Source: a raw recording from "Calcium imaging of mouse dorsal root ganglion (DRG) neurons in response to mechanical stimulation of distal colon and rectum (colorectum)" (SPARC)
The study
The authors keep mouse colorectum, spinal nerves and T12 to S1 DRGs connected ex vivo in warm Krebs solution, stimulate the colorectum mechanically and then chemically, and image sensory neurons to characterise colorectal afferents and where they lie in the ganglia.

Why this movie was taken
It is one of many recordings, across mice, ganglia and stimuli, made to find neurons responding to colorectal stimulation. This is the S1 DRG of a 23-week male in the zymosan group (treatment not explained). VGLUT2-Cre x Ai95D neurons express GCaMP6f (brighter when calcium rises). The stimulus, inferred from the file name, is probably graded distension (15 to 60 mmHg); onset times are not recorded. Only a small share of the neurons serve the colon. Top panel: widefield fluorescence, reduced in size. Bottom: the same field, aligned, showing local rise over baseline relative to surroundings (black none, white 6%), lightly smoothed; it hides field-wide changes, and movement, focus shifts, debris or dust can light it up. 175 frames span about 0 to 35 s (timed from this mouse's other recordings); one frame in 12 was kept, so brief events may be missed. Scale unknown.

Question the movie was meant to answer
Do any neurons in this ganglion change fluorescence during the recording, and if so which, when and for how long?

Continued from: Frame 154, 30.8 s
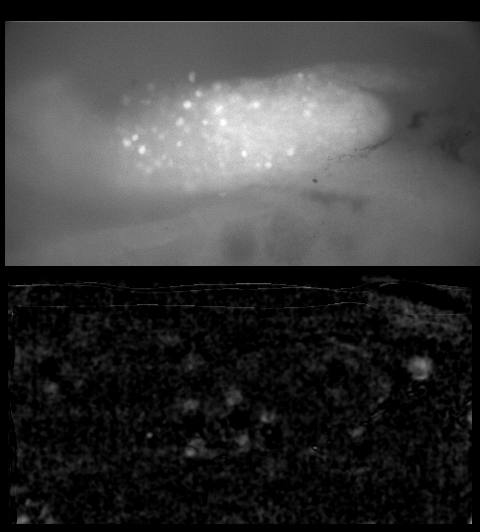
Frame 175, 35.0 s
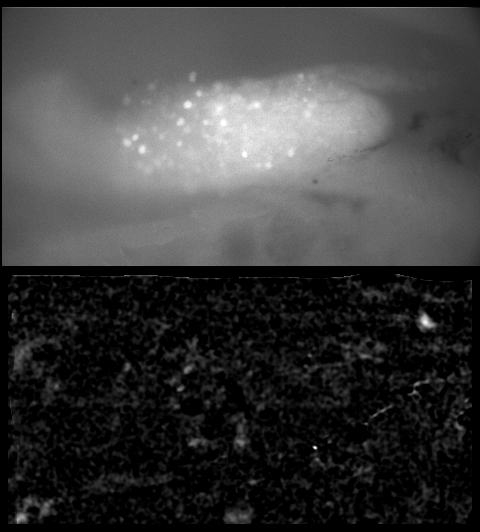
A third S1 neuron probably fires several short bursts after the fourth release, while the rest of the ganglion settles. The small spot that began to brighten at 30.8 s, in the lower ganglion toward the tip, reaches about 5% at 31.4 s and fades by 32.2 s. It rises again to about 3% at 32.4 s and to 4% at 33.4 s, and is nearly gone by 34.2 s. Each rise is quick and each fall takes about a second, as GCaMP6f does in DRG somata (PMC6513768). The later rises come while the tissue is almost still, and the spot keeps its place in the tissue, so position or dust explains it poorly. It may be an "off" response, firing provoked by the recoil, or spontaneous activity.

Most of the recoil is over by 31.4 s, followed by slow elastic settling. The lower-margin somata lose their compact signals, while the two bright somata regain their weak positional ones. No fifth pull arrives near 32 s, where the rhythm predicted it. Four pulls and then rest fit a finite stimulus series, probably four distension steps, better than ongoing gut contractions. If pressure rose, the early responder fired only at the weakest step, whereas stretch-sensitive colonic afferents usually fire more as pressure climbs, so spontaneous firing is likelier for it.

The strong patch that appears by 33.0 s lies outside the ganglion with no soma beneath it, so drifting debris or an optical change is likelier than firing.

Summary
S1 sensory neurons carry signals from pelvic targets, which other work shows include the colorectum, to the spinal cord. Spikes that invade the soma open calcium channels, GCaMP6f brightens, and pumps and mitochondria then restore resting calcium.

The ganglion was quiet until about 6 s. It was then displaced four times, starting near 6.0, 12.7, 19.1 and 25.5 s, held for about 4 to 5 s each time, then recoiled. The pulls grew roughly as 1 : 1.9 : 2.4 : 2.3, and no fifth followed. This fits distension steps transmitted through the attached nerves: an earlier study of this preparation used 5 s steps of 15, 30, 45 and 60 mmHg (PMC6513768). A second distension recording of this ganglion shows the same four-pull rhythm, while fluid-flow recordings do not. No onsets were recorded.

Three neurons probably fired, each in a different phase. One near the upper margin fired from the first pull, one in the lower ganglion late in the third hold, and one in the lower ganglion toward the tip during and after the fourth release. Other local signals tracked tissue position, and probably reflect focus, tilt or dust.

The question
Yes, three neurons probably change fluorescence. The first is a soma-sized signal beside a steadily bright soma near the upper margin: it starts at 6.2 s, peaks at about 10% at 8 to 8.5 s and is nearly gone by 12.5 s, about 6 s in all. The second, in the lower ganglion where no bright soma marks it, rises from 22.1 s, reaches about 5% near 23.3 s and is under 1% by 24.3 s, about 2 s. The third, just above a pair of bright lower-margin somata, rises at 30.8 s and peaks near 31.4, 32.4 and 33.4 s at about 3 to 5%, until about 34 s. Each stays fixed in the tissue and is absent when the tissue passes through the same position at other times, which argues for calcium over position or dust. The second is the least certain, because its end coincides with the recoil. None repeats across the pulls, so none can be called a colonic afferent. Dim, deep or briefly active neurons may have been missed.

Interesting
1. The first responder fired only with the first and smallest pull, starting within about 0.2 s of it. A rapidly adapting or fatiguing afferent could do this. But in a fluid-flow recording of this ganglion at the same focus, a spot at the same place brightened at about 1.4 s, some 4 s before the tissue moved, so spontaneous activity is likelier. Confidence is moderate. Longer no-stimulus baselines, and single pressures in random order with long rests, would separate these.

2. The second and third neurons fired late in a hold and around a release, not in proportion to the pulls. In the earlier study, high-threshold muscular afferents answered 30, 45 and 60 mmHg alike (PMC6513768), which neither cell did. Tugging on axons during the pull and recoil might excite neurons directly, or the timing may be chance. Confidence is low. Pulling the nerve without distending the gut, then distending after cutting the nerve distally, would test this; synchronised pressure recording would date each spike train.

3. A scattered minority of somata stayed bright without transients. They may express more GCaMP6f, or hold higher resting calcium, perhaps after zymosan or dissection stress. Expression seems likelier, with low confidence. The three firing neurons were not among the brightest cells, so resting brightness is a poor guide to activity. Ratiometric or lifetime calcium imaging, comparison with untreated mice and a final depolarising challenge would help distinguish these.

